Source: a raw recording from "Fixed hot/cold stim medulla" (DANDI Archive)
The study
The authors image live larval zebrafish by two-photon microscopy while the water flowing past is warmed and cooled, to ask how medulla neurons represent hot and cold. Optical planes were recorded one after another, each during its own run of the same temperature sequence.

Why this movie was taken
It is one of many such runs, not chosen for what it shows: fish 88, 6 days post fertilisation, nac -/-; Elavl3-H2B:GCaMP6s, plane index 9, aimed at the medulla (hindbrain); neighbouring regions may be included. One grey panel; each small spot is a neuronal nucleus, brighter when its neuron is active. 171 frames, each a 6.3 s average, 0-1068 s; 0.893 µm per pixel, about 400 µm across. Approximate temperature (°C): 24.6 until 26 s; 18.7 at 78 s; 25.1 at 104 s; 23.9 at 136 s; 30.5 at 162 s; 28.5 at 194 s; 33.3 at 216 s; 32.1 at 254-317 s; 18.4 at 416 s, held to 497 s; about 25 at 541-627 s; about 32 at 661-733 s; 25.5 at 806 s; 24.2 at 868 s; about 18 at 918-971 s; 28.8 at 1006 s; 25.1 at 1052 s; 30.1 at 1068 s. Averaging hides fast events. Smoothed, fixed contrast, no motion or bleaching correction; focus may drift; speckle is photon noise; orientation may be rotated or mirrored.

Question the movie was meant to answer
Does the brightness of nuclei in this plane change with water temperature, and if so, which nuclei, when and in which direction?

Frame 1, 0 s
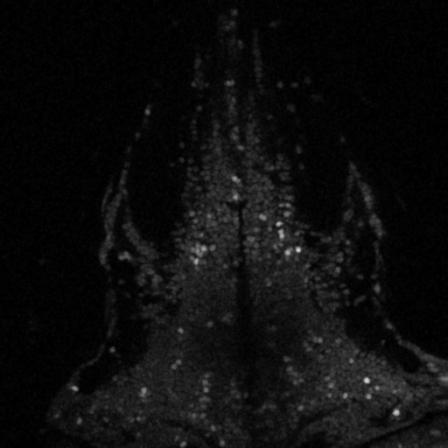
This is the hindbrain of a live 6-day-old zebrafish larva, sectioned optically so that both sides of the medulla appear together. Its neurons pack around a midline slit, probably the fourth ventricle, and the tissue narrows at one end, probably toward the spinal cord. The less crowded flanking groups may be lateral hindbrain neurons or cranial ganglia; skin probably forms the outer strands.

In other larval zebrafish work, heat-sensitive sensory neurons, including those of the trigeminal ganglion, send axons into the hindbrain, where separate neurons respond to warming, to cooling, or to rate of change. Firing admits calcium, which reaches the nucleus and brightens H2B:GCaMP6s, but nuclear calcium rises and falls over seconds, so each frame reports recent, not instantaneous, activity. The coming swings between about 18 and 33 °C test whether neurons track temperature itself or its change.

The fish now sits at a neutral 24.6 °C. Most nuclei are dim, consistent with low calcium, while a minority stand out: a cluster on each side of the midline beside the slit's narrow end, and scattered cells in the broad part. The paired clusters may be matching bilateral populations. These cells could be spontaneously active or simply express more sensor; only changes over time can tell.

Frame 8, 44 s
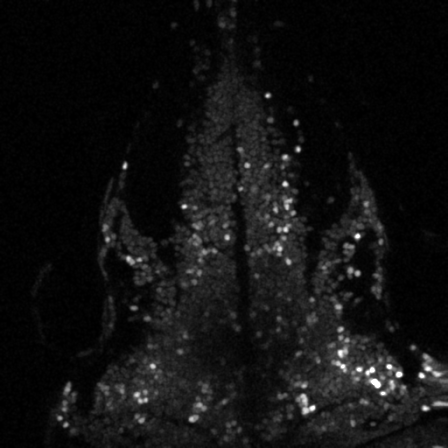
Cooling appears to be recruiting hindbrain neurons on both sides. The water starts to cool from 24.6 °C at about 26 s and is near 22.5 °C by now. Between 25 and 44 s the signal rises by about a third in one lateral cluster of the broad hindbrain, which was already the brighter and still holds the brightest nuclei (the stronger side), and by about half in its dimmer partner. The flanking groups and nuclei along the medulla's edges join too. One isolated neuron just outside the narrow medulla on the stronger side goes from barely visible at 31 s to bright by 44 s. Rising H2B:GCaMP6s here probably reports cumulative firing, driven by cold-sensitive input or by the temperature change itself.

The tissue shifted through the focal plane before about 25 s, exposing more of the midline slit and different lateral cells, so nuclei cannot be matched safely to the start. Only the brightening after that, in a steadier plane, is good evidence of activity. Some of these neurons were already bright by 25 s, so arousal or a movement could also contribute. The unequal sides may reflect a tilted section. The slit's apparent end at 0 s was therefore partly a matter of depth, not a fixed landmark.

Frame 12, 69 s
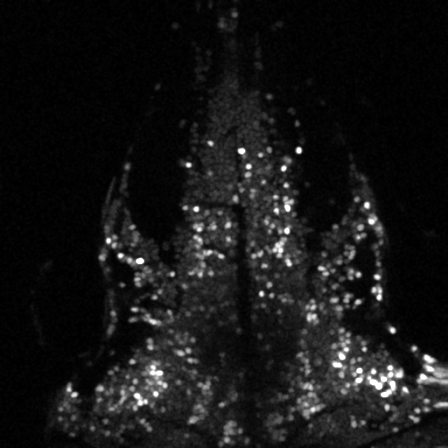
Cold drive now builds through the hindbrain on both sides. As the water falls toward about 19-20 °C, neurons in both lateral clusters brighten steadily; the dimmer cluster has been gaining nuclei since about 31 s and nearly matches the other by 69 s. Paired groups beside the slit strengthen somewhat later, by one or two frames, and more nuclei light up in the flanking groups and near the midline. The isolated neuron outside the narrow medulla reaches full brightness. This staggered build-up suggests differing cold thresholds or accumulating calcium, and perhaps relay from sensory input to downstream neurons.

Much of the narrow medulla stays dim, so recruitment is selective and not a general effect of cold on the sensor. A few nuclei at the narrow end's outer edge fade after 57 s, perhaps because their response was brief, but gaps in the tissue also change shape, so slight focal drift could contribute. The two lateral clusters differ mainly in brightness; any lag between them is no more than about one 6 s frame, so a tilted section remains a sufficient explanation. Temperature and its rate of change remain inseparable here.

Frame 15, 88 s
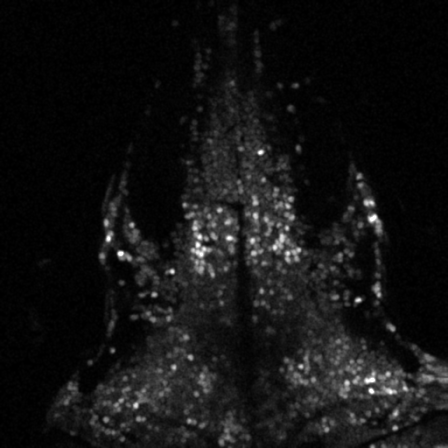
The lateral hindbrain neurons appear to lose their cold-evoked drive as the water passes its minimum, near 18.7 °C at 78 s, and rewarms toward roughly 21 °C. Both lateral clusters peak at 75 s, soften by 82 s and by 88 s have lost about half or more of their gain, with the brightest nuclei left at the outer edge of the stronger side. Nuclear calcium clears over seconds, so a fall in firing near the turning point could produce this.

However, the section has also started to move in depth: different nuclei come into view at the medulla's narrow end, others vanish, and fibrous tissue at the outer margin dims too. Some of the lateral loss is therefore probably a change of cells rather than of activity.

The paired groups beside the slit remain bright, keeping roughly three-quarters of their gain as regions, which argues against a uniform loss of signal. They may hold calcium longer or respond to something other than cooling; staying bright through further warming would weaken a simple cooling-rate explanation.

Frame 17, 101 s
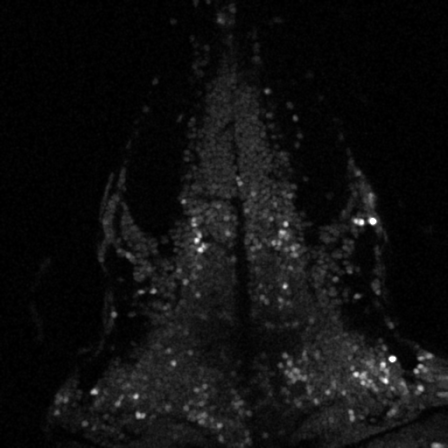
The paired neurons beside the slit now seem to lose their drive as the water rewarms from about 21 to nearly 25 °C. Many of their nuclei dim by 94 s, and by 101 s only a few at each group's outer edge stay bright. They did not persist through warming, so slow calcium clearance after a cold or cooling response remains plausible for most of them. The flanking groups dim too, while dim nuclei stay visible there and in the narrow medulla, so those cells are probably just quiet.

Warming does not silence everything: the stronger side's medial and lateral hindbrain clusters keep bright nuclei. A few cells by that side's outer strand become very bright only at 101 s. If they are ganglion neurons, they could be warming-sensitive, but this is a guess. The section is still shifting in depth, and the outer strands also dim, so part of the loss, and these new cells, may reflect focus.

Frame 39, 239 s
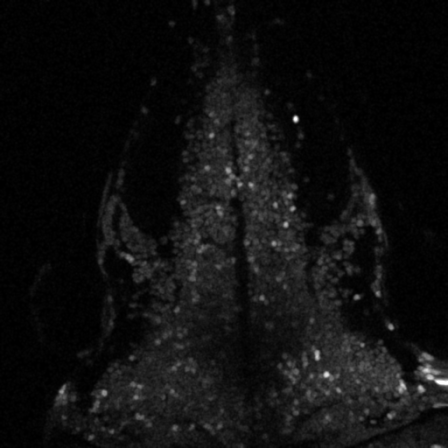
A few neurons seem to follow warming, and the medulla shows a brief burst near the heat peak. The pair by the stronger side's outer strand stays bright to about 119 s, fades as the water settles near 24 °C, lights again at 157-170 s as it warms to 30.5 °C, and more weakly at 214-226 s. It is dim at 207 s at a depth much like that of 119 s, so focus alone does not explain it. An isolated nucleus just outside the narrow medulla, nearly invisible at 24-25 °C from 125 to 150 s, brightens by 157 s and stays bright to 239 s: a candidate for sustained warm coding.

At 214 s, as the water nears its 33.3 °C peak, many neurons light up on both sides of the narrow medulla and beside the slit, with the stronger side's broad cluster. The section jumps in depth just before, but the fading by 226 s occurs in a steady plane. Many of the same cells return at 233 s, once the water has begun to cool slightly, and most are dim by 239 s at about 33 °C. Rising temperature therefore cannot be the whole cause; arousal or movement is likely to contribute. Few of these cells took part in the cold response. No such burst accompanied the warming to 30.5 °C.

Some outer nuclei of one slit-side group stay bright to 119 s and lose about half their brightness by 138 s, outlasting the cold by tens of seconds.

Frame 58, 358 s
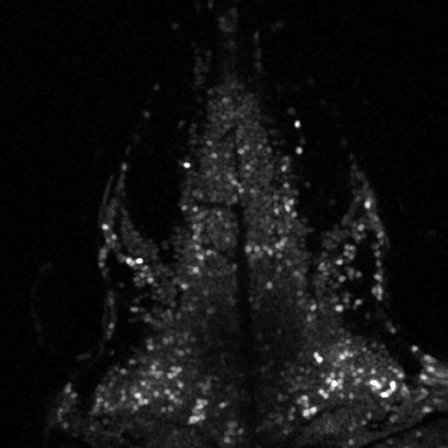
Cooling itself, rather than absolute cold, now seems to drive the hindbrain. Through the 32 °C plateau most neurons stay dim, in line with adaptation to heat. Water begins falling after 317 s. By 339 s, at probably about 29 °C, individual neurons brighten in both lateral hindbrain clusters and in the flanking group on the stronger side. By 358 s, near 26 °C, both flanking groups, the medulla's edges and a band beside the slit have joined. Because these neurons respond while the water is still warmer than neutral, a fixed cold threshold near 22 °C is unlikely. They probably signal falling temperature or cooling relative to the adapted state, although release from heat-driven inhibition or arousal could contribute.

One medial group on the stronger side stays bright from 258 to 320 s, so not every neuron falls silent in steady heat; this could be tonic warm coding or ongoing activity.

The 339 s onset occurs in a steady plane, but the section shifts by 358 s, so some newly bright cells may have entered focus.

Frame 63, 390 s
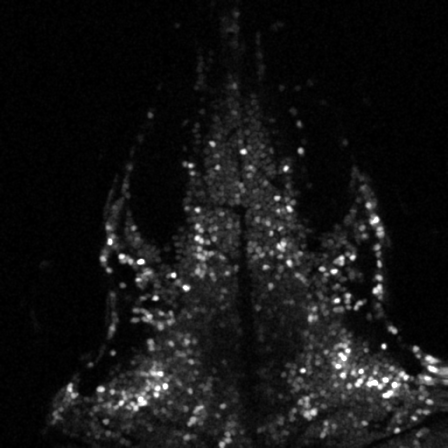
Cooling drive keeps building across the hindbrain as the water falls from about 26 to probably 22 °C. In a fairly steady plane from 377 to 390 s, both lateral clusters brighten further, and neurons along the medulla's edges and beside the slit strengthen on both sides, as do parts of the flanking groups. Since the water probably cools at a roughly constant rate, a pure rate signal should level off; the continued growth suggests increasing cold drive or calcium accumulating in nuclei. The coming hold near 18 °C should separate these: neurons signalling only change should fade, while those coding cold should stay bright.

The response remains selective, with many narrow-medulla nuclei staying dim. The tissue shifted in depth between about 364 and 377 s, replacing some lateral nuclei, so the loss of a bright medial pair is probably not silencing. Nuclei along one outer strand also brighten; they may be sensory or other peripheral cells, but slight refocusing could contribute.

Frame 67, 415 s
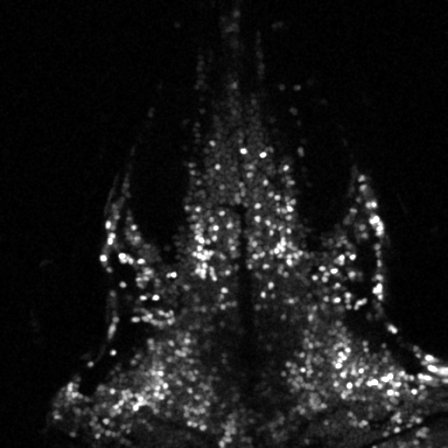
Deepening cold recruits more of the medulla as the water falls from about 22 to 18.4 °C. Neurons in the paired groups beside the slit brighten progressively on both sides: more nuclei join by 396-402 s, and the groups are denser and brighter still by 408-415 s. One dim neuron in the narrow medulla becomes bright by 402 s and stays so.

Both lateral clusters were already active and gain mainly moderately bright nuclei on their medial sides, while their brightest cells change little, though display saturation could hide further growth. Medullary neurons thus seem to follow the lateral ones, perhaps through higher cold thresholds, later relay or slower calcium build-up. The far narrow end stays mostly dim, so this is not a general effect of cold on the sensor.

A small depth shift around 402 s probably explains some new nuclei near the midline and the loss of a few lateral cells. Absolute cold and continued cooling remain inseparable until the hold.

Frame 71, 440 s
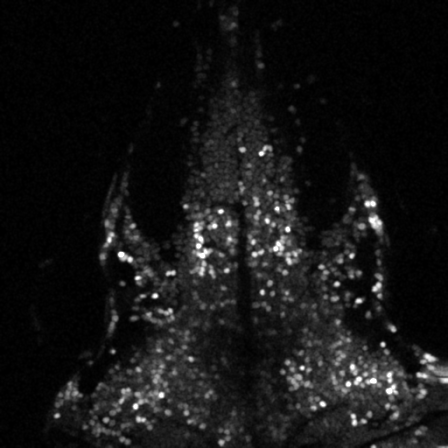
Many hindbrain neurons lose their drive once cooling stops, though the water stays cold near 18.4 °C. From 421 to 440 s the flanking groups fall fastest, to about half of their cold-evoked gain, and the weaker lateral cluster and the narrow medulla fall to about two-thirds. This favours neurons signalling falling temperature, or adapting within tens of seconds, over a purely tonic cold code; gradual calcium clearance would stretch the decline.

The decline is uneven. The paired slit-side groups and the stronger lateral cluster keep about three-quarters or more of their gain, as do two cells in the narrow medulla. These neurons may carry a sustained cold signal or adapt more slowly; the rest of the hold can tell. The stronger side's slit group and scattered narrow-medulla cells brighten slightly at 434 s with no temperature step, so ongoing activity rides on the decline.

The section creeps back in depth as the cold holds, shown by new lateral nuclei and dimming along an outer strand, and this probably accounts for some of the loss. The selective, progressive fading in regions that still show many of the same cells suggests a real fall in activity too.

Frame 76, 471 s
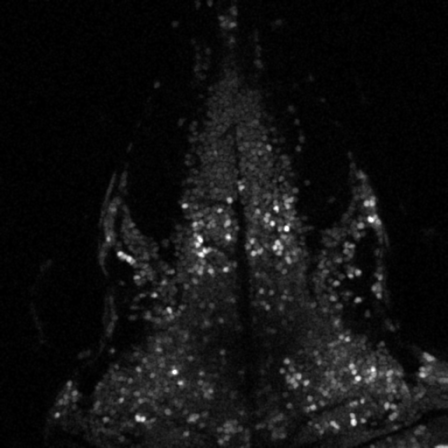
The cold response keeps decaying although the water stays near 18.4 °C, so much of this hindbrain activity is adapting or signals cooling, not a lasting cold level. By 471 s, about 55 s into the hold, the flanking groups, the weaker lateral cluster and the narrow medulla keep only about an eighth to a quarter of their cold-evoked gain. The small group of bright neurons in the narrow medulla fades progressively by 452-459 s, so my suggestion that these cells carry a sustained cold signal now looks wrong; they seem to adapt more slowly.

The paired slit-side groups weaken too, but keep about 40% of their gain, with a bright subset on both sides. The stronger lateral cluster keeps nearly as much, so slower decay is not special to the slit-side neurons. These cells are candidates for tonic cold coding, though ongoing activity unrelated to temperature is possible. One nucleus at the stronger side's lateral edge brightens at 446 s and has faded again by 471 s with no temperature step, perhaps spontaneous firing.

Changing lateral nuclei and tissue margins indicate continued depth drift through the hold, which probably exaggerates the losses.

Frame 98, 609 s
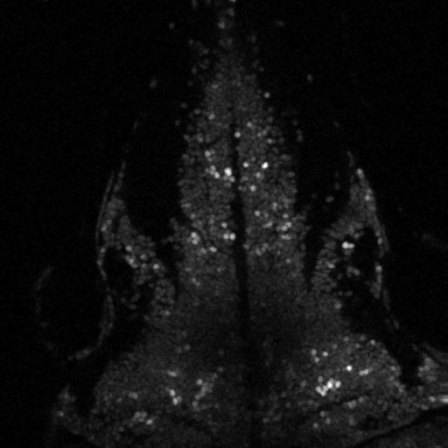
A remnant of the cold response persists, then warming removes it. At 490 s, about 75 s into the 18.4 °C hold, slit-side, lateral and flanking groups have stopped declining and remain roughly 30-45% brighter than in a similar section at 19 s, when the water was 24.6 °C. A sustained cold component therefore seems to be shared by many groups, though the match in depth is imperfect. It fades once rewarming starts, as expected of lost cold drive or inhibition by warming.

The pair of neurons by the stronger side's outer strand lights from about 515 s, stays bright to 553 s and is gone by 566 s, matching its behaviour in the first rewarming and supporting warming-sensitive, perhaps ganglion, neurons. The isolated candidate warm neuron brightens at 522-534 s, weakens, returns briefly near 559 s and is dark by 566 s at 25 °C, so it behaved transiently here.

At 553 s, in steady neutral water about 12 s after warming ended, neurons brighten together in the narrow medulla, beside the slit and in both lateral clusters, and dim again within one or two frames. Some movement precedes it at 547 s. Such a burst needs no ongoing temperature change, so a swim or arousal event is likely. By 603-609 s scattered narrow-medulla neurons brighten again without a temperature step, consistent with ongoing activity, though slight refocusing could add some.

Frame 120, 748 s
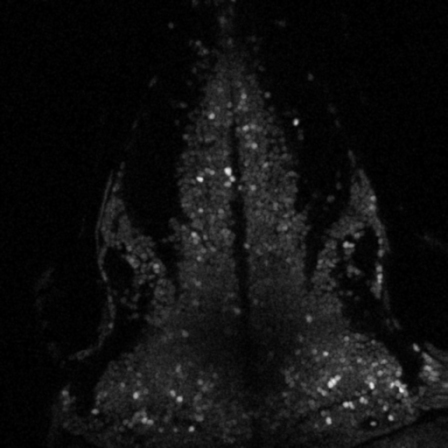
The medulla bursts twice here, once with fast warming and once without it. At 647 s, with the water near 29 °C, narrow-medulla neurons light on both sides of the slit, most strongly by 653 s and more on the stronger side, and most have faded by 672-678 s at 32 °C. Largely the same neurons fired at 214 s in a similar section, which fits warming-rate coding or adaptation, although a stereotyped motor or arousal event would also recur. The tissue jumped in depth at 647 s, so the onset is less certain than the fading.

At 729 s, after more than a minute of steady 32 °C and before cooling begins near 733 s, narrow-medulla neurons brighten on both sides again, with the stronger lateral cluster, and subside by 742-748 s. No temperature change accompanies this, so ongoing, arousal or movement-related activity can produce such bursts, and the warming explanation for the others weakens.

The pair by the stronger side's outer strand lights again at 647-666 s and fades by 678 s on the warm plateau, as expected of neurons signalling warming. The isolated nucleus just outside the narrow medulla, dark at 609 s, brightens by 635 s as warming starts and stays bright to 748 s. A comparable section showed it bright at 28-29 °C and dark at 24-25 °C, so it remains the candidate for sustained warm coding.

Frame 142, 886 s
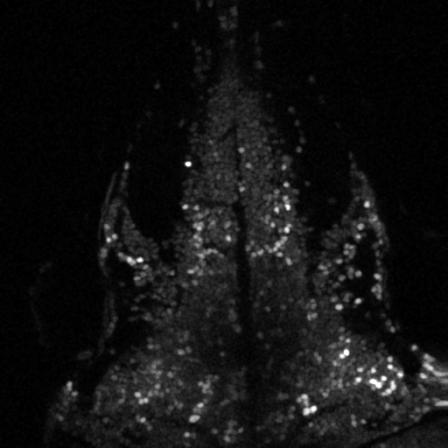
Cooling drives the hindbrain twice here, with a pause between, the clearest sign so far that many neurons signal falling temperature or adapt, not absolute cold. As water falls from 32 °C toward 25.5 °C, slit-side pairs, both lateral clusters and the flanking groups brighten by 773 s and more by 792 s. They begin dimming by 817 s and are mostly quiet by 842-861 s, although the water is near 24-25 °C, cooler than when they were activated. Renewed cooling, probably to about 22 °C by 886 s, brings the same groups back. A few slit-side and stronger-side lateral cells stay active through the pause, so residual cold drive or ongoing activity is possible.

The outer fibrous tissue also dims and returns, so temperature-linked focus shifts probably exaggerate both responses; selective nuclear brightening argues against focus alone.

Two neighbouring neurons outside the narrow medulla, about 24 µm apart, behave in opposite ways. The warm-coding candidate stays bright to about 800 s, falls to a third of its brightness by 811-848 s near 25 °C, recovers partly at 855-861 s and is nearly dark by 873 s. Its neighbour, silent on the warm plateau, lights at 785-817 s while the water cools and fades when cooling pauses, as it did in the earlier coolings: a good single example of a cooling-driven cell.

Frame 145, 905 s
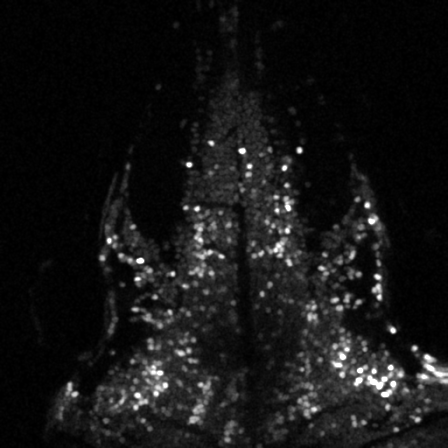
Deepening cold recruits further hindbrain neurons as the water falls from about 22 to probably 20 °C. Both lateral clusters gain nuclei from 892 s, the weaker one again trailing its partner by about one frame. More medial cells join the stronger cluster, and both flanking groups strengthen. Slit-side pairs, already partly active, brighten a little later than the lateral clusters.

A few narrow-medulla neurons, some beside the midline, rise from dim or near-invisible at 886 s to very bright by 905 s, while most neighbours stay dim. Similar late recruitment accompanied the earlier deep cooling, supporting higher cold thresholds, later relay or slow calcium build-up in a small subset.

The lateral nuclei also sharpen and a bright medial group on the stronger side breaks up, so slight refocusing probably contributes; the stepwise rise of narrow-medulla nuclei at fixed positions is better evidence of firing.

The isolated warm-coding candidate is dark in this cold, while its cooling-driven neighbour becomes very bright between 892 and 905 s, so the two neurons keep their opposite responses.

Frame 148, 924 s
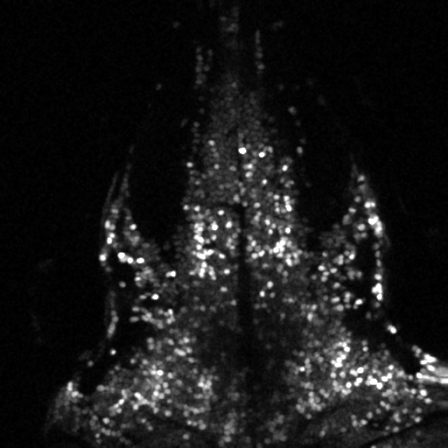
Slit-side medullary neurons are now recruited strongly on both sides as the water reaches about 18 °C. Little changes at 911 s, but by 917 s more nuclei brighten in both pairs, and by 924 s the groups are denser and extend toward the midline. Narrow-medulla neurons join more widely, especially on the stronger side, so late recruitment is broader than the small subset I described at 905 s. The same lag behind the lateral clusters appeared in the earlier deep cooling, supporting higher cold thresholds, later relay or slow calcium build-up. Growth just after cooling ends at about 918 s fits calcium lag or a cold-level signal; the hold must separate them.

The flanking groups strengthen, and moderately bright nuclei fill both lateral clusters. Changed lateral nuclei from 917 s indicate a depth shift, so some recruitment is apparent only. The cooling-driven neuron outside the narrow medulla already fades from 911 s and is dim by 924 s, when most of the population is still rising, so it signals falling temperature or adapts quickly. The nearby warm-coding candidate stays dark.

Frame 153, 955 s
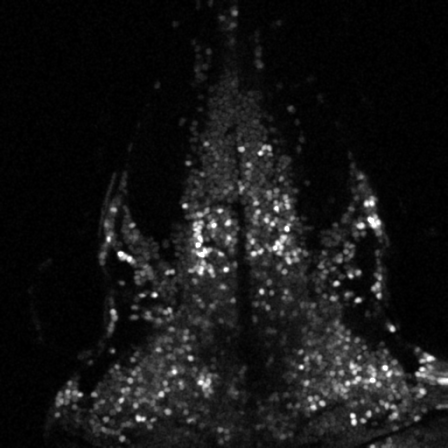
The second cold hold drains the hindbrain response more slowly than the first, and unevenly. With the water near 18 °C, by 955 s, about 37 s after cooling ends, the flanking groups and the weaker lateral cluster keep about half of their cold-evoked gain, while both slit-side pairs and the stronger lateral cluster keep 70-80%. That is too much for simple calcium lag, so these neurons carry a sustained cold signal or adapt more slowly, and persistence is not special to the slit-side cells. After a similar wait in the first hold, slit-side and stronger lateral neurons kept only about half. The shorter cooling here may have left less time to adapt, but this is a guess.

Narrow-medulla neurons recruited late fall to about two-thirds by 942 s and then level off, so they too have a transient and a more persistent part. A compact medial group in the weaker lateral cluster also persists.

Every group is still about 1.6-2.4 times brighter than at 848 s, a roughly comparable section at 24.6 °C, so the cold response is real even though changing lateral nuclei and dimming along the outer strands show some depth drift. The uneven decay argues against bleaching or a uniform effect of cold on the sensor.

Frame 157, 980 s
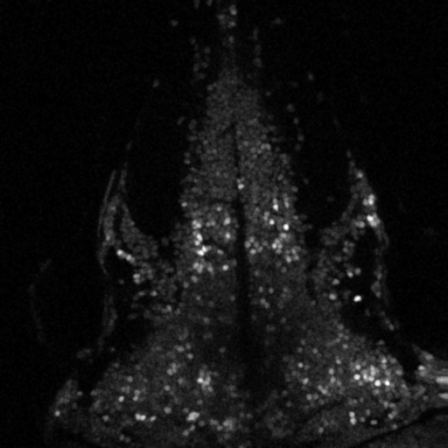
The cold response collapses around the start of rewarming, not only beside the slit. Both slit-side pairs and the stronger lateral cluster are still at 70-85% of their peak gain at 961 s, slip to about 50-70% by 967 s, just before the water is thought to start warming at 971 s, and reach about a third by 980 s, when it has risen only to about 19 °C. The narrow medulla, the weaker lateral cluster and the flanking groups fall alongside them to about 10-20%. The same loss accompanied the earlier rewarming, supporting lost cold drive or inhibition by warming. Because the fall begins slightly early, slow adaptation probably contributes, unless the water reached the fish's surroundings warmer than the approximate trace shows.

The lateral clusters and flanking groups keep fading, but an outer group in the stronger cluster stays bright, and one flanking neuron on that side stays conspicuous at 974-980 s while its neighbours dim. Warming drive or ongoing firing could explain it.

The section shifts from 967 s and the outer strands dim, so focus probably exaggerates the losses, especially laterally.

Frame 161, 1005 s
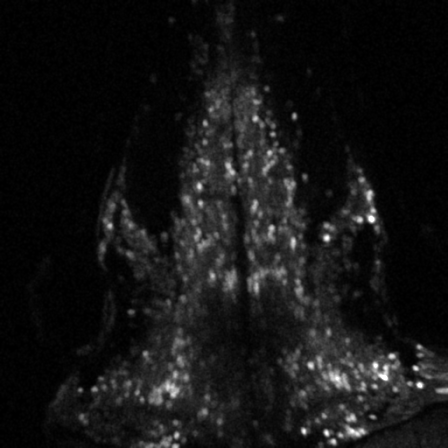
The hindbrain falls quiet through most of the rewarming, then erupts. As the water climbs from about 19 to 26 °C, slit-side pairs and lateral clusters keep dimming, leaving few bright slit-side nuclei by 999 s, in line with lost cold drive. By 1005 s, near 28.5 °C, neurons light up along both sides of the narrow medulla, in a band flanking the slit, and in both lateral clusters.

Nuclei look stretched along the body axis in this frame, more than in any other, so the fish probably moved during it. Steep warming alone had not triggered the burst over the previous 25 s, and similar bursts occurred at 553 and 729 s in steady water, so swimming or arousal is the likelier cause here, perhaps provoked by heat. Displaced tissue prevents matching cells.

The pair by the stronger side's outer strand brightens from 987 s, ahead of the burst and as in previous rewarmings, which supports warming-sensitive, perhaps ganglion, neurons. The isolated warm-coding candidate also switches on by 993 s, near 24 °C, while its cooling-driven neighbour stays dark. The flanking neuron noted at 980 s has faded.

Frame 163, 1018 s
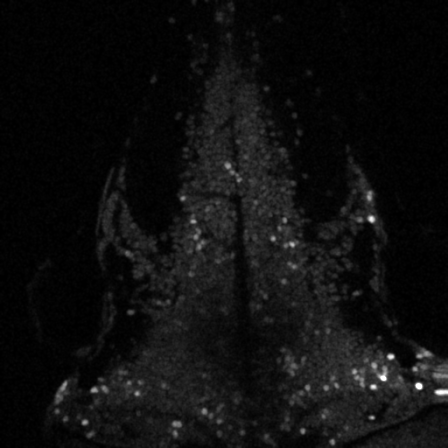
The hindbrain burst ends almost as abruptly as it began, while the water holds near 29 °C. By 1011 s most neurons in the narrow medulla, the band flanking the slit and both lateral clusters have dimmed; by 1018 s only scattered cells stay bright. Because the heat persists, the burst was not a sustained heat-level signal. Nuclei look round again, so a brief swim or arousal event is plausible, although the end of warming would also fit.

Some neurons outlast the burst: a small row on each side of the slit, the stronger cluster's outer and medial groups, and the pair by that side's outer strand, which is dimmer by 1018 s, as expected once warming stops. Near the narrow medulla's midline a pair of neurons reappears by 1018 s; cooling has not begun, and the same pair was bright at 119-207 s in other sections, so refocusing or ongoing firing explains it best.

The isolated warm-coding candidate goes dark by 1012 s although the water is near 29 °C. That counts against a steady warm code unless the depth shift after 1005 s has hidden it. The same shift probably exaggerates the population's loss, and clearing calcium may account for part of the remaining fade.

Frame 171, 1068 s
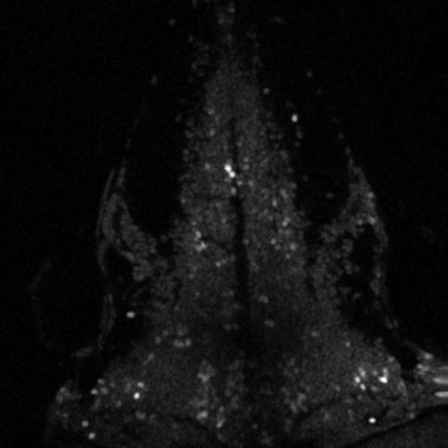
Mild cooling from about 29 to 25 °C between 1018 and 1052 s probably gives only a weak version of the cooling response. Scattered neurons on both sides of the narrow medulla and beside the slit brighten by 1037-1043 s. The stronger lateral cluster and two flanking neurons on that side follow by 1043-1049 s, all while the water is still warmer than neutral. Most of the lateral and flanking cells dim by 1062 s, once rewarming has started, as expected for lost cooling drive, although depth shifts after 1024 s and 1049 s also replace lateral nuclei. The cooling-driven neuron outside the narrow medulla does not respond this time.

The pair of neurons near the narrow medulla's midline becomes very bright by 1037 s and stays so through rewarming. The section has returned to a depth like that at 195 s, where the same pair was bright, so refocusing on continuously active cells explains it better than cooling does.

Rapid warming to 30.1 °C revives a few stronger-cluster cells by 1068 s but triggers no burst, and the warming-linked pair by the outer strand stays dim, perhaps because calcium lags or the movie ends too soon. The isolated warm-coding candidate is moderately bright again from 1062 s, near 28 °C. Movement or arousal therefore fits the 1005 s burst better than a simple temperature threshold.

